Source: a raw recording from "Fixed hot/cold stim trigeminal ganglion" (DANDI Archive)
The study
The authors use two-photon calcium imaging in larval zebrafish while flowing water is warmed and cooled in a fixed sequence, to study how neurons of the trigeminal ganglion (somatosensory neurons of the head) respond to hot and cold; the description also names the lateral hypothalamus.

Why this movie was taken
It is one of many recordings, with several planes per fish, each with its own run of the sequence. This is plane index 1 of fish 60, 5 days old, nac -/-; Elavl3-H2B:GCaMP6s. The indicator sits in neuronal nuclei and brightens as calcium rises. The plane was aimed at the trigeminal ganglion; neighbouring brain and ganglia may be in view, and no structure is labelled. The file name's 'vglut' may mean a second label. Single grey panel, 198 frames, 0-1073 s, 13 raw frames (5.4 s) averaged per frame, so brief events are blurred; 0.434 µm per pixel. Contrast is fixed; motion and bleaching are uncorrected, and sideways or depth shifts can mimic activity. Water: about 24 °C at start, 19.9 at 83 s, 24 at 114-141 s, 29.4 at 181 s, 32.2 at 229 s, about 31 to 314 s, 19.5 at 424 s, 18.7 at 504 s, 24-25 at 553-633 s, 31 at 670-743 s, 24.1 at 879 s, 18.7 at 973 s, 27 at 1015-1035 s, 28.5 at the end.

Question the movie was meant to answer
Does fluorescence of individual nuclei change with water temperature, and if so, which nuclei, when, and with warming or cooling?

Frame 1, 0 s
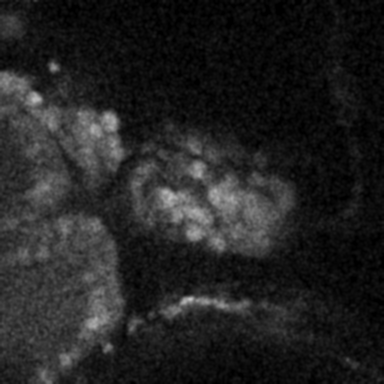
The trigeminal ganglion relays head-skin sensation to the brain. Each neuron sends one branch to free endings among the skin cells and another into the hindbrain. From other work, warming opens heat-gated channels such as TRPV1 in some of these endings, and larval zebrafish ganglia also contain neurons that respond to cooling. The resulting spikes let calcium into the soma and then the nucleus, where H2B-anchored GCaMP6s reports it slowly, smoothing activity over seconds. The temperature sequence probes which neurons follow heat, cold or the change itself, and whether they adapt.

At about 24 °C, before the first cooling, the brain's edge lies beside two groups of packed nuclei outside it: a small wedge against the brain and a larger, more lateral cluster. Either or both could be trigeminal; a neighbouring cranial or lateral-line ganglion is also possible. In both, a few nuclei outshine dimmer neighbours, and part of the lateral cluster blurs together, probably because nuclei overlap in depth. Brightness in one frame mixes resting calcium with indicator expression and focus, so the brightest nuclei are not necessarily active. The thin bright strand behind the lateral cluster does not look like packed nuclei, and its identity is uncertain. This is the baseline; no thermal response can be judged yet.

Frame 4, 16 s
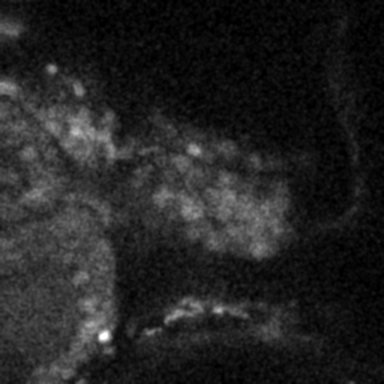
The imaged section is sliding to a different depth through the brain and ganglia, so these changes mostly show different cells rather than cells changing their calcium. The changes build up from 0 to 16 s and affect structures that should not share a response: the brain's edge shifts and changes outline, both clusters lose nuclei that were distinct and gain others, the strand breaks into separate pieces, and a faint curved line, possibly skin, sharpens lateral to the larger cluster. Fish movement or settling of the preparation probably causes this.

One compact spot at the brain's margin brightens from 5 s and is much brighter by 11 and 16 s. It could be a neuron whose nuclear calcium rose, but a bright nucleus entering the plane would look the same. The general dimming of the lateral cluster likewise cannot be read as reduced firing. The water has probably cooled little by now, so no thermal response is established, and the first frame is no longer a safe cell-by-cell baseline.

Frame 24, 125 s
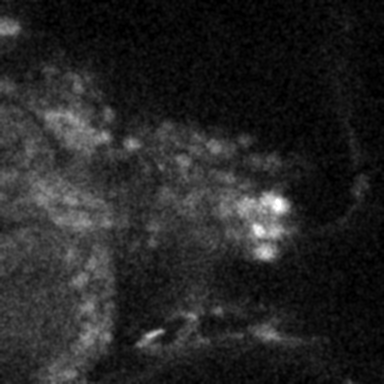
A few neurons probably responded to the cooling. From 16 to 109 s the section holds nearly steady, so nuclei can be followed. In the wedge beside the brain, one nucleus brightens from 49-54 s, after about 2 °C of cooling, peaks at 82 s near the coldest water, and is back to its starting level by 109 s during rewarming. A nucleus on the near margin of the lateral cluster rises from 71 s, also peaks at 82 s and is dim by 98 s. These two follow the cooling closely. A small nucleus at the front of the wedge behaves differently: it peaks at 71 s, is dark at the coldest point and lights again at 114-120 s, after rewarming. A nucleus in the brain's edge flashes at 65-76 s. Most neighbours barely change, as expected if only some cells are cold-sensitive, but one cooling cannot exclude spontaneous firing.

Between 109 and 125 s the plane shifts again: brain texture, wedge and strand all change together. Several nuclei at the far lateral end of the cluster are now very bright. They may be newly exposed cells, cells excited by rewarming, or cells activated as the fish moved; this frame cannot separate these.

The spot at the brain's margin stayed bright through cooling and most of the rewarming, then faded from 114 to 125 s in step with the shift, which favours a bright nucleus entering and leaving the plane.

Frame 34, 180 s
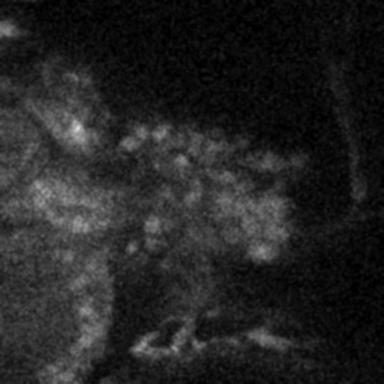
Neurons at the far lateral end of the cluster fired together twice, which largely rules out the earlier idea that they were merely newly exposed. Most of the first burst is gone by 131 s, although the lowest nucleus fades more slowly, to about 147 s. The same nuclei then brighten as a group at 169 s, peak at 174 s, brighter than before, and are dim by 180 s. Signals in this indicator have been modelled with a decay constant of about 3.5 s (PMC9940913), so spikes that stop abruptly could leave little signal one or two frames later. The bursts are therefore brief volleys rather than sustained firing.

The cause is less clear. The second burst came at the end of the warming ramp, near 29 °C, which could suit heat-sensitive cells, but the first came at about 24 °C after rewarming. Touch-sensitive neurons excited by a movement of the fish, or a movement triggered by heat, are also plausible. If these cells belong to the anterior lateral line ganglion, which lies close beside the trigeminal ganglion (PMC10423815), water motion is another possible drive.

Other neurons follow their own course. One at the brainward end of the front margin brightens gradually to 153 s and fades by 163 s, outside either burst. One wedge nucleus starts to brighten from 163 s as the water warms. By 180 s the plane has moved, changing the strand and revealing nuclei on the cluster's brain-facing side, so that wedge rise is only a candidate response.

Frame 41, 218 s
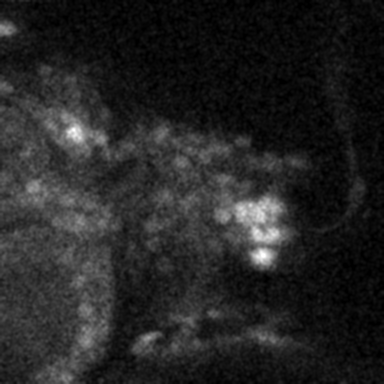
Neurons at the far lateral end of the cluster probably fire together again, while one wedge neuron may be following the warmth itself. At least half a dozen neighbouring lateral nuclei go from dim and blurred at 212 s to very bright at 218 s, with water near 31 °C; the burst is slightly weaker than the one at 174 s. The lowest nucleus is recognisable throughout and brightens in place, while most of the cluster does not, which favours calcium entry over refocusing. The lowest nucleus and one or two above it had already brightened weakly at 196 s, when the water had slipped back to about 28.7 °C, and faded by 207 s.

The firing does not track temperature smoothly: these cells fired at 29 °C, were silent near 29 and 30 °C, then fired again. Heat-evoked movement exciting touch-sensitive neurons remains possible, and a plane shift around 207-218 s may exaggerate the jump.

The bright wedge nucleus behaves quite differently. It has brightened gradually since the warming began, from 180 through 207 s, and is brighter again at 218 s, while the wedge around it changes little. Sustained firing in a warmth-sensitive neuron would fit, although slow drift into the nucleus would look similar.

The small nuclei on the brain-facing side fade with the drift, so their loss is not evidence of silencing.

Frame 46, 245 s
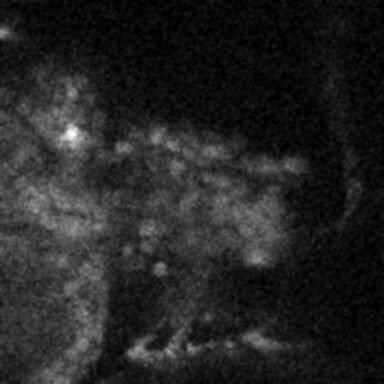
The lateral neurons fire in discrete, synchronized bursts instead of staying active while the water is hot. The 218 s burst is still partly visible at 223 s and gone by 229 s, around the 32 °C peak. At 234 s the same group, including the recognisable lowest nucleus, lights up again, more strongly; about a third of the signal remains at 240 s and none at 245 s, near 32 °C. Rapid loss with recurrence in the same cells fits nuclear calcium clearing between short spike bursts and argues against slow drift as the cause.

Temperature alone would not switch these cells off and on within 16 s. Heat could make sensitive neurons burst together, or repeated heat-evoked movements could excite touch-sensitive neurons. Nothing in this interval records movement directly: the brain and strand shift slightly, but no more at 234 s than in quiet frames.

The bright wedge nucleus does not follow the bursts. It reaches its highest level by about 229 s, at the temperature peak, and stays there, as a neuron firing steadily to warmth would.

The small round nuclei on the brain-facing side emerge gradually as the strand changes shape, so they are probably drifting into focus.

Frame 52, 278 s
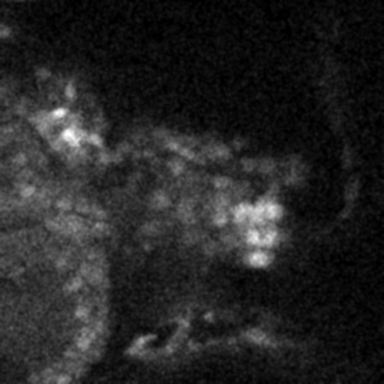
The lateral neurons light up together twice more, at 256 and 278 s, although the water holds near 31 °C, so steady heat cannot be setting the timing. Heat may still raise their excitability, or make the fish move and so excite touch-sensitive neurons.

The 256 s event is clean evidence for firing: the same nuclei brighten while the brain edge, strand and wedge barely change. The group is dim again by 261 s. With a decay constant of about 3.5 s reported for this indicator (PMC9940913), roughly a fifth of the signal should survive one frame, so this loss is slightly faster than expected; warmth may speed clearance, and a small depth change may add to it.

At 278 s the lateral group fires again, and a second wedge nucleus, forward of the persistent bright one, flashes in the same frame. The strand has moved a little and the small brain-facing nuclei have been sinking out of focus since about 256 s, so that flash is not yet evidence of a heat response.

The bright wedge nucleus stays near its maximum throughout, consistent with a lasting response to warmth. A nucleus inside the brain also flickers at a higher level than before the heat, possibly receiving heat-related input, though drift into focus is an alternative.

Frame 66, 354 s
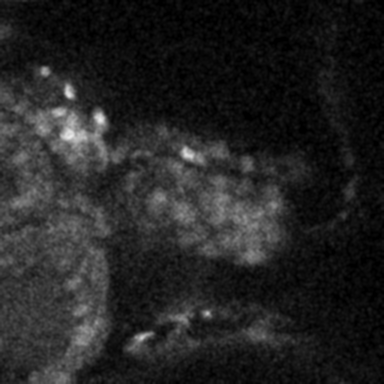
Cooling from the hot plateau probably excites a scattered set of neurons while the lateral group's bursts weaken and stop. The 278 s burst has faded by 283-289 s. Weaker group bursts follow at 300, 310 and 321 s, near 31 °C, and a last one at 338 s, when the water has cooled to about 30 °C; none follows to 354 s. The bursts die away as the heat does.

On the near margin of the lateral cluster, one nucleus brightens at 316-327 s, just as cooling begins, and fades by 338 s; its immediate neighbour brightens at 338 s and stays bright to 354 s. The cluster's lowest nucleus hardly moves, so these are two cells, not one sliding sideways. In the wedge, two front nuclei brighten repeatedly, one of them strongest at 343-349 s. A nucleus just off the wedge's outer edge lights up abruptly at 332-338 s, is dark by 343 s and returns at 354 s.

The water is still about 31 °C at the first of these events and 28 °C at 354 s, so these cells would be sensing the fall rather than absolute cold. Some front wedge activity began before cooling, from 294-310 s, so it is weaker evidence. The margin neuron active from 338 s lies close to one that stood out during the first cooling, but identity is unproven. Slow drift continues, making the least stable flashes less secure.

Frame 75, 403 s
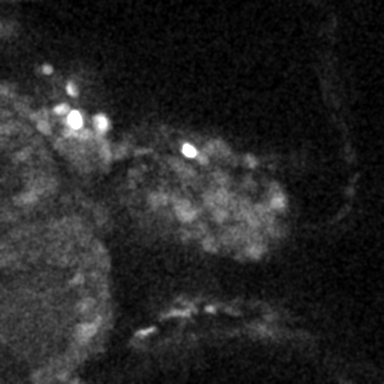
A few probable cold-responsive neurons fire more strongly as cooling continues, while most of the lateral cluster stays quiet. In the wedge, one nucleus emerges by 365-370 s, outshines its neighbours by 381 s and stays very bright to 403 s; the outer-edge nucleus strengthens alongside it, and another at the front brightens at 403 s. Sustained nuclear calcium suggests repeated firing as the water falls from roughly 26 to 22 °C. A single nucleus at the lateral extremity of the cluster also brightens moderately from about 376 s and stays brighter to 403 s, so cooling excites at least one neuron there while the group shows no burst.

The pair on the lateral cluster's near margin gives the best evidence for firing. The neuron that dominated at 354 s fades by 370-376 s, recovers at 381 s and is very bright from 392 s. Its more lateral neighbour brightens from 387 s, peaks at 392 s and has lost most of its rise by 403 s while the first stays bright. A shared depth shift would hardly separate touching cells this way, so they probably differ in threshold or adaptation, though spontaneous bursts remain possible.

The wedge nucleus that stayed bright through the heat begins to dim after 381 s, as a warmth-responsive cell should. Brain and strand change modestly over the same period, however, so drift may contribute to the wedge changes.

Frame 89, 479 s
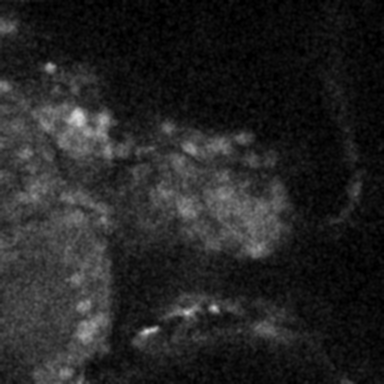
The probable cold-responsive neurons fall silent one after another while the water stays cold, so they seem to signal cooling more than steady low temperature. Water temperature levels off near 19 °C by 424 s. The front wedge nucleus is bright at 409-414 s and lost by 430 s. The near-margin neuron of the lateral cluster is still bright at 430 s, declines steadily from about 436 s and is weak by 458 s. The wedge's outer-edge nucleus drops between 441 and 458 s, and the single nucleus at the cluster's lateral extremity fades over a similar period. The main wedge nucleus lasts longest, fading clearly only after 463 s. Brain edge and strand change little until 468 s. This order spans half a minute or more, far longer than the few seconds H2B-GCaMP6s needs to dim (PMC9940913), so it probably reflects firing that adapts at different rates. Intrinsic inactivation of cold-gated currents is one possible cause, but the channel cannot be identified here.

A small nucleus farther forward on the cluster's margin brightens at 430-441 s, dims by 452 s and brightens again at 458-468 s, perhaps firing intermittently in steady cold. By 479 s brain texture changes, so refocusing may contribute to the final dimming. The far lateral group shows no burst.

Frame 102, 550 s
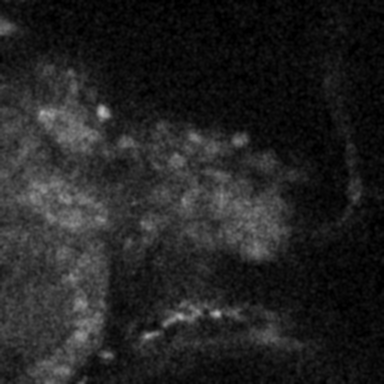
Three neurons on the front margin of the lateral cluster fire in turn around the switch from cold to rewarming. The most brainward of them brightens from 496 s, still near 19 °C, is brightest at 507-512 s and is dim by 528 s. Its neighbour brightens as that one fades and peaks at 534-539 s, when the water has reached 22-23 °C. A third, farther lateral on the same margin, strengthens slowly and peaks at 523-534 s. Brain and strand are nearly steady until 528 s, so these are probably separate calcium transients. The first could be intermittent firing in the cold, since it had already fired twice there, and the others rewarming responses, but one event each cannot exclude spontaneous bursts.

The main wedge neuron, still bright at 490 s, fades by 528 s, continuing its slow decline as cooling ends.

From 534 s the section shifts, so the nucleus that appears at the wedge's outer edge, brightest at 545-550 s, and the second neuron's dimming by 550 s are less certain. The far lateral group stays quiet despite the rewarming and this shift, so neither alone is enough to explain its earlier bursts.

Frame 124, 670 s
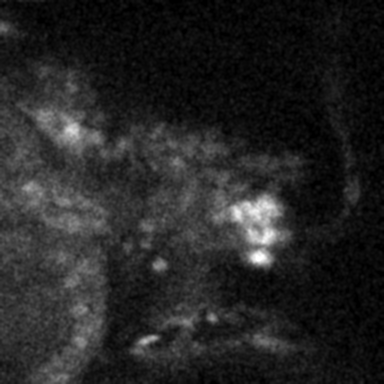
Neurons at the far lateral end of the cluster fire together again on the second warming, which strengthens their link to heat. They stay dim through the hold at 24-25 °C and at 648 s, near 27-28 °C. The whole group, including the recognisable lowest nucleus, lights up at 659 s, near 29 °C, is dark at 664 s, and lights up more strongly at 670 s, at 31 °C. Brightening, loss and recovery within 11 s fit two short volleys. The strand and small brain-facing nuclei show a depth shift too, but those small nuclei were also in view at 572-588 s while the lateral group was dim, so refocusing alone is unlikely to explain the jumps. Heat-gated channels in their skin endings could drive this directly, or heat could evoke movement that excites touch-sensitive neurons.

The wedge nucleus that stayed bright on the first hot plateau brightens again with the warming, gradually, from about 640 s to 670 s. Its return at the same place on the second warming strengthens it as a candidate that follows warmth, though the section is also drifting back.

One neuron far lateral on the cluster's front margin fires briefly at 615-626 s during the steady 25 °C hold, so it was probably spontaneous. The bright outer-edge wedge nucleus was gone by 572 s, and the near-margin neurons stay quiet, as expected if warming does not drive the cold-responsive set.

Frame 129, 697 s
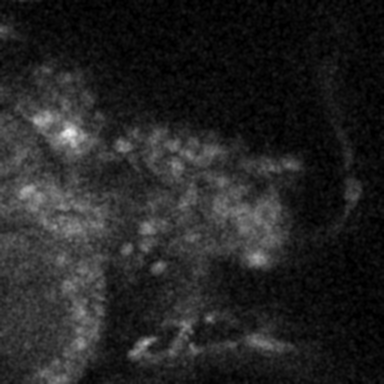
The lateral neurons fire in another synchronized burst while the water holds near 31 °C, so heat may permit these bursts, but steady temperature does not time them. Their nuclei, still bright at 675 s, are dim by 681 s, become brightest at 686 s and fade through 692 s to 697 s. The lowest nucleus brightens in place. The 692-697 s fade is close to what nuclear GCaMP6s would show after a short volley, but the loss by 681 s is faster. A second wedge nucleus is clearer at 681 and 697 s, when the lateral group is dim, so a small displacement of the tissue probably accompanies the bursts and exaggerates some swings. That would suit heat-evoked movement exciting touch-sensitive neurons, without proving it.

The bright wedge nucleus ignores the bursts and stays high, as on the first hot plateau.

One small brain-facing nucleus peaks at 681 s, while its neighbours change little, and is much dimmer at 697 s when similar structures are back in view. This suggests a brief burst of its own, outside the lateral group.

A neuron at the brainward end of the cluster's front margin brightens at 686-692 s and weakens by 697 s. It stands apart from the margin neurons active in cooling, so it does not show that the cold-responsive set fires in heat.

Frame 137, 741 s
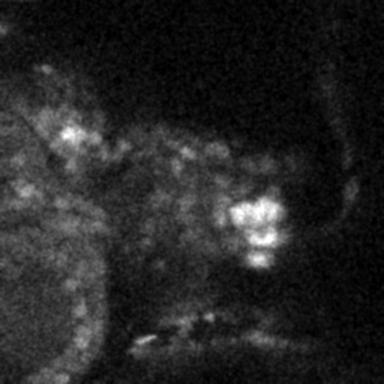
The lateral neurons keep firing in synchronized bursts during the hold near 31 °C, at irregular intervals and with varying strength: a burst at 708 s that is fading at 714 s, a weaker one at 724 s, and a strong one at 741 s, with dim gaps between. None exceeds the 686 s burst, so the response is not simply building up with time in the heat. The last rise is good evidence for calcium entry, because the whole group, including the lowest nucleus, brightens between 735 and 741 s while brain edge, strand and wedge barely change. The group is dim at 730 s, one frame after the 724 s burst, which is at the fast end for nuclear GCaMP6s, so a small depth change may add to the drop.

The bright wedge nucleus remains high throughout, a sustained signal quite unlike these bursts.

Two other neurons follow their own timing. One brain-facing nucleus brightens at 703 s as its neighbours fade, and is nearly lost by 735 s. One at the brainward end of the front margin is brightest at 708-719 s, then fades. These probably fired independently in steady heat, although gradual drift, which removes the remaining brain-facing nuclei, may have contributed to their loss.

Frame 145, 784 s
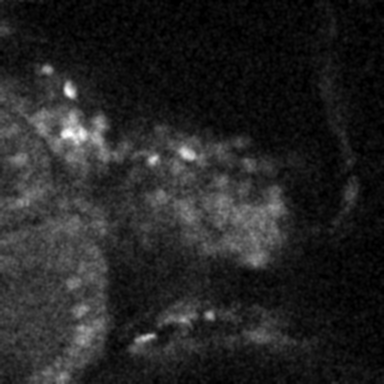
Renewed cooling probably recruits the scattered cold-responsive neurons again, while the lateral group's bursts weaken. The water starts to fall from 31 °C after about 743 s and is near 28.5 °C by 784 s. On the lateral cluster's near margin, one neuron already faintly bright at 746 s strengthens from 768 s, and a smaller nucleus closer to the brain joins it abruptly at 779 s. Candidates in similar places brightened early in the previous long cooling, supporting sensitivity to falling temperature even in warm water. At the front of the wedge, a nucleus flashes on at 768 s, fades through 773 s, is nearly lost at 779 s and returns at 784 s. This decline over two frames is compatible with calcium clearing between separate volleys, though depth jitter may add to it.

The lateral neurons are dim by 746 s and brighten only weakly and together at 773-779 s, near 29 °C, before falling quiet at 784 s. The same decline in burst strength followed the start of the first long cooling, consistent with heat promoting the bursts. The bright wedge nucleus has not yet dimmed.

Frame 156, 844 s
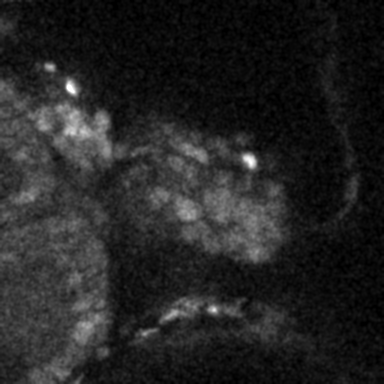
The cooling probably recruits neurons along the lateral cluster's front margin in sequence. The near-margin neuron already active at 784 s is brightest at 795-806 s, then fades while the water is still falling from roughly 28 to 26 °C. A second neuron, farther lateral on the same margin, shows only a hint at 806 s, brightens sharply by 817 s, peaks around 822-833 s and begins to dim by 844 s. Brain edge and strand change little through this handover, so separate calcium rises fit better than a shared depth shift. The two cells may differ in cold threshold and adapt during the fall, though spontaneous bursts remain possible. The small nucleus nearer the brain is gone by 795 s, having fired only briefly or slipped out of focus.

The front wedge nucleus stays bright apart from a dip at 817-822 s, while the wedge's central nuclei dim slowly. By 844 s strand and brain texture have changed, so sharper nuclei inside the cluster are probably drift. The lateral group shows no burst, again consistent with its activity needing heat.

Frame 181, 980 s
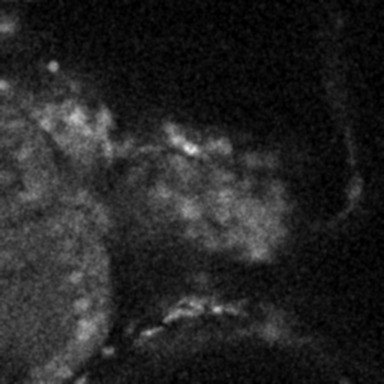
Further cooling probably recruits more cold-responsive neurons as earlier responders fall silent. On the lateral cluster's front margin, the most lateral nucleus of a short row fires first and alone, brightening at 850 s, strongest at 861 s and nearly dark by 866 s, while the water is still near 24.5 °C. The row's other nuclei brighten by 888 s (roughly 23 °C); at least three adjoining nuclei are very bright from 915 to 948 s and fade at 959-980 s. The brightest spot shifts along the row, which shows separate neurons with different time courses. The main wedge nucleus follows, rising from 910 s, brightest at 920 s and fading by 980 s. It lies where a nucleus brightened in both earlier coolings, so it is the most repeatable cold candidate.

The front wedge nucleus is bright to 926 s, with brief dips, then drops sharply by 937 s. The margin neuron farther lateral dims at 866-871 s, recovers to full brightness by 893-910 s, is nearly lost by 926 s and returns weakly at 948 s; it therefore probably fires repeatedly. The wedge nucleus that stayed bright in the heat has returned to a low level by about 930 s.

Brain edge and strand change only modestly, so staggered thresholds and adaptation fit better than a common shift. The far lateral group shows no burst.

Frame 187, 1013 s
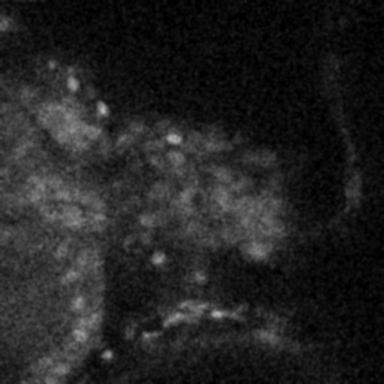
Rapid rewarming from about 19 to 27 °C probably excites a scattered set of neurons while the cold-responsive row on the lateral cluster's front margin finishes fading by 997 s. The front wedge nucleus appears at 997 s, peaks at 1002 s and dims by 1013 s. It lies where a nucleus fired during cooling and, briefly, after the first rewarming, so if it is the same cell it is not a pure cold detector and may answer fast temperature change in either direction. In the wedge, a nucleus at the lateral edge is brightest at 1002 s, one on the brain-facing side at 1002-1008 s, and one at the front outer edge at 1008 s. An outer-edge nucleus also brightened during the previous rewarming, which slightly strengthens that doubtful response. Brain edge and strand are already moving from about 997 s, so the staggered peaks suggest separate firing but drift may shape them.

At the cluster's lateral end, one nucleus flashes only at 1002 s while the rest of that group stays dim. So abrupt a loss is slightly faster than nuclear GCaMP6s alone should allow, so it may be a single neuron's volley cut short by refocusing.

By 1013 s brain texture shifts and nuclei appear behind the cluster, so the newly bright margin nucleus and the lost wedge nuclei may reflect refocusing.

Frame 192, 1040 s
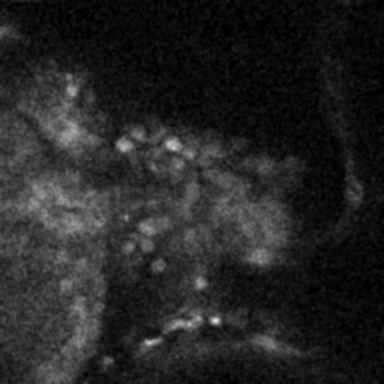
The lateral cluster's neurons show no common response to the hold near 27 °C, but a few probably fire independently. Much of the early change is drift: from 1013 to 1024 s the strand reshapes, the wedge's outer-edge nucleus disappears, and small brain-facing nuclei and round nuclei at the brainward end of the front margin sharpen together.

After that the section is steadier and two of those front-margin neighbours diverge. One is clearest at 1029 s and then weakens, while the other brightens sharply at 1040 s, just after the water has started to cool slightly from 27.3 °C. That favours calcium entry in the second, though one event cannot link it to the temperature change. A nucleus behind the cluster, on its brain-facing side, strengthens to 1024 s, stays bright to 1035 s and is dim at 1040 s with its neighbours little changed. It probably fired, and the single-frame loss is near the fastest fade expected of nuclear GCaMP6s.

The margin nucleus noted at 1013 s outlasts the drift, so it was not just a passing refocus. It lies within the row active during the last cooling. The far lateral group stays quiet, although it has burst at temperatures both below and above this, so its silence does not fix a threshold.

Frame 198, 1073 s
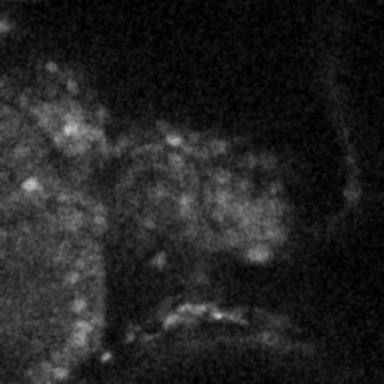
Front-margin neurons on the lateral cluster probably fire during a brief cooling and fall quiet as the water warms again. The water drops from 27 °C at 1040 s to 25.5 °C at 1057 s, then climbs to 28.5 °C by the end. The brainward neuron bright at 1040 s dips at 1046 s, is brightest at 1051-1057 s and fades by 1068 s. A more lateral margin neuron lights up abruptly at 1051 s, stays bright to 1062 s and is faint by 1073 s. The persistent neuron between them, in the row active during the last long cooling, strengthens over the same seconds, peaks at 1057 s, at the temperature minimum, and is fading by 1073 s. All three peaks therefore fit the cooling, and the persistent neuron is the best candidate because its place has responded before. The other two are less certain, since the lateral one also fired around the previous rewarming. The small brain-facing nuclei dim from 1051 s and the strand is reshaped from 1057 s, so drift probably contributes to the losses.

A bright nucleus inside the brain appears at 1073 s and may simply have entered the plane. The far lateral group shows no burst up to 28.5 °C, although it burst once near 24 °C and again near 29 °C, so temperature alone does not predict its activity.

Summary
Trigeminal neurons carry head-skin signals to the hindbrain. Their spikes raise nuclear calcium, which H2B-GCaMP6s reports over seconds. The imaged depth settled early (0-16 s) and then drifted partly in step with temperature. A wedge nucleus and a nucleus on the lateral cluster's margin brightened during the first cooling, peaking at 82 s. Neurons at the cluster's far lateral end then fired in brief synchronized bursts: near 24 °C (125 s), at 29 °C (169-174 s), and repeatedly through the heat (218-278 s), weakening to a last burst at 338 s as cooling began. One wedge nucleus instead brightened gradually with warming and stayed bright. Long cooling recruited wedge and margin neurons (338-430 s), which faded one by one in steady cold (430-528 s). All three patterns returned: lateral bursts at 659-741 s and weakly at 773-779 s, sustained wedge brightness on the second plateau, and cooling-associated activity at 768-980 s. Rapid rewarming brought brief wedge activity (997-1008 s), and a short dip to 25.5 °C coincided with margin activity (1051-1062 s).

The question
Partly answered. Individual nuclei probably change with temperature, in three ways. Wedge and front-margin nuclei brighten as water cools, even from near 30 °C; the main wedge site was active in all three coolings (82, 370-468, 915-964 s) and most fade in sustained cold, suggesting sensitivity to falling temperature, with adaptation. A neighbouring wedge site follows warmth, staying bright on both hot plateaus (218-381 and 670-800 s). The far lateral group bursts mainly from 29 °C upward but is dim between bursts, and the 125 s burst near 24 °C weakens a pure heat account. Two other planes of the same fish contain similar warm-following wedge nuclei, and one repeats the cold-responsive wedge pair in all three coolings. In that plane the lateral group also bursts at about 21 °C and 27 °C, so it does not need heat. Temperature-linked drift, few repeats and uncertain ganglion identity prevent a full answer.

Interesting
1. Lateral neurons burst together while hot water is nearly steady. Heat-evoked movements may excite touch-sensitive neurons, heat-sensitive neurons may share a burst trigger, or the group may belong to the nearby anterior lateral line ganglion and sense water motion. Synchrony is nearly certain, because no other part of the section lights up so strongly with the group; the cause is not. The fades are near the fast limit of the indicator (decay constant about 3.5 s, PMC9940913), so small displacements may exaggerate some swings. Tail tracking, paralysis, a calcium-independent nuclear reference and TRPV1 mutants would separate these.

2. During cooling, neighbouring margin neurons hand activity over: at 316-338 s, at 387-403 s, at 806-844 s, then along a row at 850-980 s. Staggered thresholds and adaptation could let the population encode successive stages of a fall. Moderately sure; spontaneous firing remains possible. Repeated ramps at different rates and starting temperatures, with volumetric imaging, would test it.

3. Warm-following and cold-following nuclei lie side by side in the wedge, one signalling a lasting state and the other a change. Moderate confidence, because similar cells appear in other planes but depth drifts with temperature. The front wedge site, active in cooling and at 1002 s on rewarming, may report change in either direction. A trigeminal marker, atlas registration, depth-corrected imaging and single-cell tracing to skin endings would resolve cell type and ganglion.

